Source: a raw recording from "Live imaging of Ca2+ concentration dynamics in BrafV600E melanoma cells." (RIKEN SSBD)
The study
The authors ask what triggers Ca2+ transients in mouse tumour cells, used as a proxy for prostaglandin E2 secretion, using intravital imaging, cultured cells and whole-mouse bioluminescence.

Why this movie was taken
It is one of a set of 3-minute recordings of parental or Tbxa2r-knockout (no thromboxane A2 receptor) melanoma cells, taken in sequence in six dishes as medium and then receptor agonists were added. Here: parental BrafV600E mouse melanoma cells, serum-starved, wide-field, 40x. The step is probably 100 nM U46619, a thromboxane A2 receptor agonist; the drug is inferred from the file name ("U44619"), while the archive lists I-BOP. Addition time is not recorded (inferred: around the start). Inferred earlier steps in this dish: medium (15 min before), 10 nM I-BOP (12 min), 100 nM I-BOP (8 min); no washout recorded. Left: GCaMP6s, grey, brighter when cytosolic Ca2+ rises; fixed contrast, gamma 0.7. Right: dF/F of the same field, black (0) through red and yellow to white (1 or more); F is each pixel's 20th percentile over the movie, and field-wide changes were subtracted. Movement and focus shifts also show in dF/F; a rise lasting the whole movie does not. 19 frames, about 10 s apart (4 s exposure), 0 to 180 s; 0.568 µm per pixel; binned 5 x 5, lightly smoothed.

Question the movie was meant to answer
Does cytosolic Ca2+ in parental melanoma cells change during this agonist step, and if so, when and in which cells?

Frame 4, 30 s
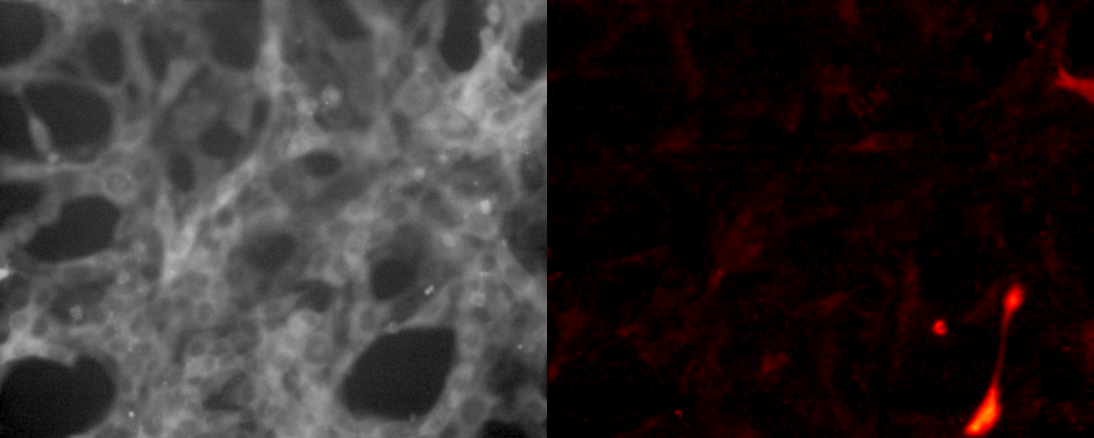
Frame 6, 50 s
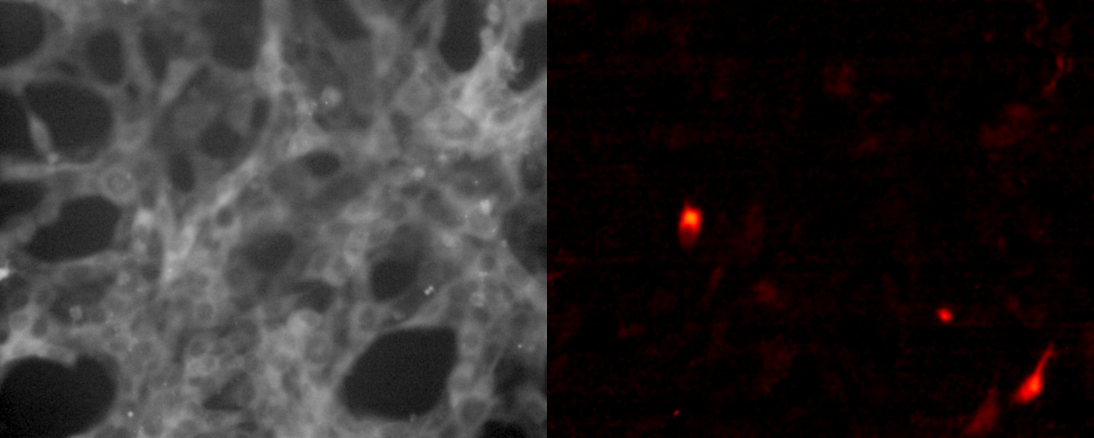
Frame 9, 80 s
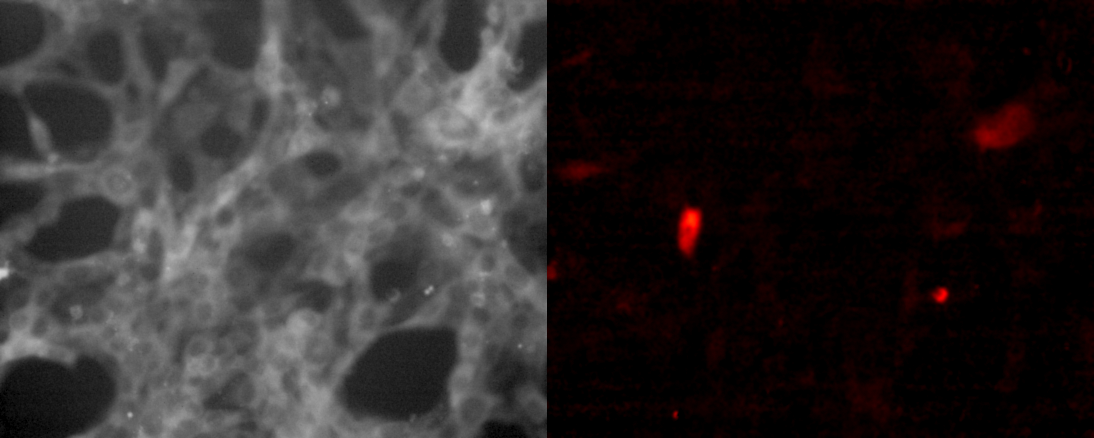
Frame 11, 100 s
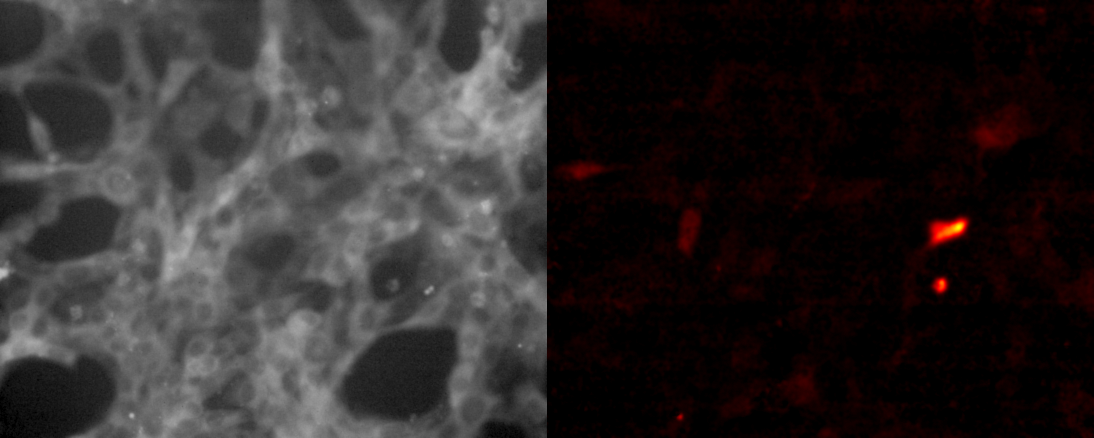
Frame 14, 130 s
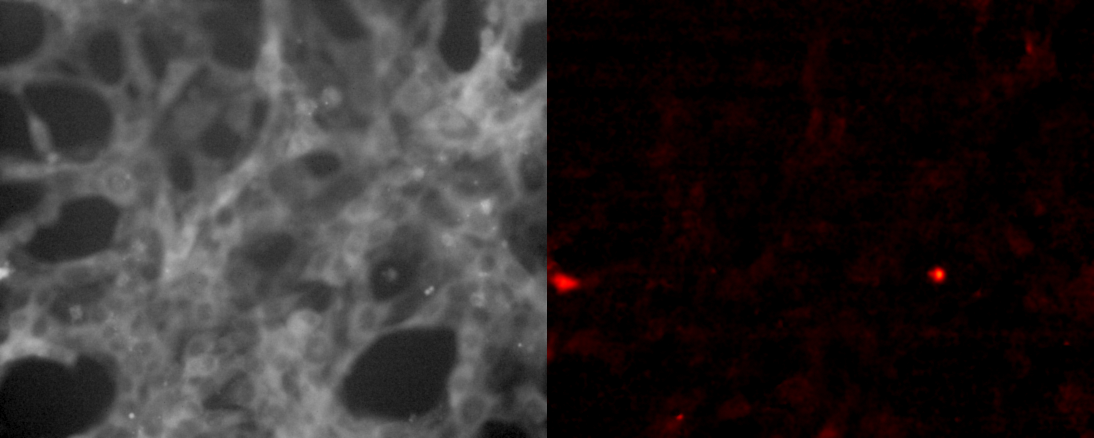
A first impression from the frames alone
The slender cell leads or ties in both rounds, and the large body fires one frame after Ca2+ in the slender process reaches it. Seen: in round one the slender cell and the large body are both on by 30 s and the neighbour by 50 s. In round two the slender cell body is on at 150 s, and its process brightens toward the far end at 160 s while the neighbour starts. The large body switches on at 170 s. The notes took the changed order as evidence against a relay, but in neither round does another cell of this trio precede the slender cell, and each round takes about 20 s. Inference: the process may act as a contact that passes IP3, Ca2+ or released ATP to cells at its end, with variable delay, somewhat like the Ca2+-conducting membrane tubes described in gliomas. Common recovery times could give the same pattern, and two rounds are few.

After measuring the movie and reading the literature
Calcium spreads down a process; relay unproven
In presumably drug-stimulated melanoma cells a calcium rise visibly spreads down one cell's thin process and the cell at its end lights up next, but this order is resolved in only one of two rounds, and no test here separates a true relay from independently pulsing cells.

The claim needs a perturbation or long, fast recordings, and neither exists here. Whether the slender cell excites its partners is untested.

What is seen is one trio with two rounds. All three cells fire twice, the grey channel agrees with dF/F and the field does not drift. In the same dish in medium the trio is silent, so the agonist is a plausible but untested cause; I-BOP was added in between.

The slender cell leads or ties in 2 of 2 rounds. The large body follows the filling of the process in 1 of 2. In that round the evidence is clear: at 150 s the slender soma is at plateau while its process falls to 24% of its later value at the far end; at 160 s the process has filled and a weak signal, 0.143 falling to 0.002, sits at the contact end of the body; at 170 s the body is on. Leakage between frames cannot make this, since frames before an onset hold at most 5% of it. So Ca2+ spreads outward within a process, at order 3 µm/s.

Round one is a tie. There the body had reached 71-80% of peak while the process looked only as filled as at 150 s, which speaks against the Ca2+ front as the trigger. This rests on adding two cells' signals, a model that fits 30 s but fails 40 s, so it is suggestive only. In round two the neighbour rose before most of the body. A cell outside the trio preceded both rounds.

Leadership in both rounds is weak evidence. The four cells that fire twice do so 110-140 s apart. Simulated independent cells with such periods cluster like this in 10% of cases; once they do, some cell leads or ties in both rounds 90% of the time. For a trio and leader named in advance the probability would be 0.026, which counts against pure chance, but this trio was picked afterwards. Nearby cells are no more synchronous than shuffled ones: 3 of 8 pairs, p=0.35, low power.

The body's own process overlaps the slender one for about 20 µm, making contact plausible, but an overlying process tip could also produce the faint 160 s signal; its lateral position does not decide. One cell with two swellings is less likely but not excluded.

Independent pulsing is about 50% likely, variable-delay coupling 33%. The nearest opened paper, PMC3310865, already shows Ca2+ transmission through nanotubes, and PMC11457690 describes periodic, directed activity in glioma networks. Konishi 2021, the likely source, could not be read.

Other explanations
1. Variable-delay coupling at the contact (gap-junction IP3/Ca2+, or ATP): about 33%. For: round 2, 1 of 1 resolved order from slender to body; body signal at the contact end first; overlapping processes. Against: tie in round 1; neighbour before body in round 2; no near-pair enrichment. A relay that needs the Ca2+ front to reach the tip is further weakened by round 1 (suggestive).

2. One cell with two swellings: about 10%. For: continuous structure; f17+f19 exceeds f5 by 0.07-0.12 in the overlap, and no additive two-cell sum fits f5. Against: slender soma dark while the body peaks; overlap lights, fades at f18 and relights from the body side at f19.

3. Shared upstream source (top-right cell, mixing): about 6%. That cell leads in 2 of 2 rounds, but is about 130 µm away, with no connecting wave and most cells between dark.

4. Artefact: about 1%. Binning and smoothing blur space, and a 4 s exposure every 10 s blurs time. Signal leaking from a later frame is excluded: in five onsets the frame before holds -2 to 5% of the onset value. A drifting bright spot near the gap is separate debris. The 20th-percentile baseline does not create the order, because an independent grey baseline gives it too.

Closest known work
Nearest opened: PMC3310865 (passages). Tunnelling nanotubes in ARPE-19 cells transmit Ca2+ signals after mechanical stimulation; Cx43 at one end of 44%. Same: Ca2+ along a thin link. Differs: identified 50-300 nm nanotubes and another cell type; here a process 7-8 px (about 4 µm, blurred) wide, and transfer is not shown.

PMC11457690 (opened, passages): glioblastoma networks in vitro with periodic cells, microtubes and directed Ca2+ transients. Same: tumour cells, leader cells. Differs: many cells and statistics there; one trio, two rounds here.

PMC10945702 (opened, passages): MDCK Ca2+ transients cause PGE2-mediated PKA spread, not Ca2+ relay.

Not opened: PMC5640625 (astrocyte waves by gap junction and ATP); PMC2680961 (U46619 Ca2+ response and desensitisation); PMC4702115 (NAADP Ca2+ signalling in B16 melanoma).

Left as new: only a single example of outward Ca2+ spread in a melanoma cell process followed by the contacting cell.

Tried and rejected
Drift, saturation, baseline and leakage from later frames: rejected. Spatial clustering: none, each event p=0.49, each cell once p=0.23-0.63 for 40-100 µm; few events.

Additivity in the process: f4 fits f16+f18, f5 fits no sum; f5 also exceeds f17 by 0.06-0.07 in the mid process, above the body's reach. Not decisive, and it weakens the round-1 argument.

Lateral position of the faint f17 body signal: centroid within the noise range of a scaled-down f19 body in 2 of 3 bands, just outside (0.3 px) in the third. It cannot tell body entry from an overlying process tip, so my earlier view that it lies to one side is dropped.

My first estimate (0.17 for both rounds; round 2 nearly guaranteed) was replaced by simulation: 0.10, and 64%.

Process and cell borders are not resolved at rest in grey, so contact cannot be confirmed.

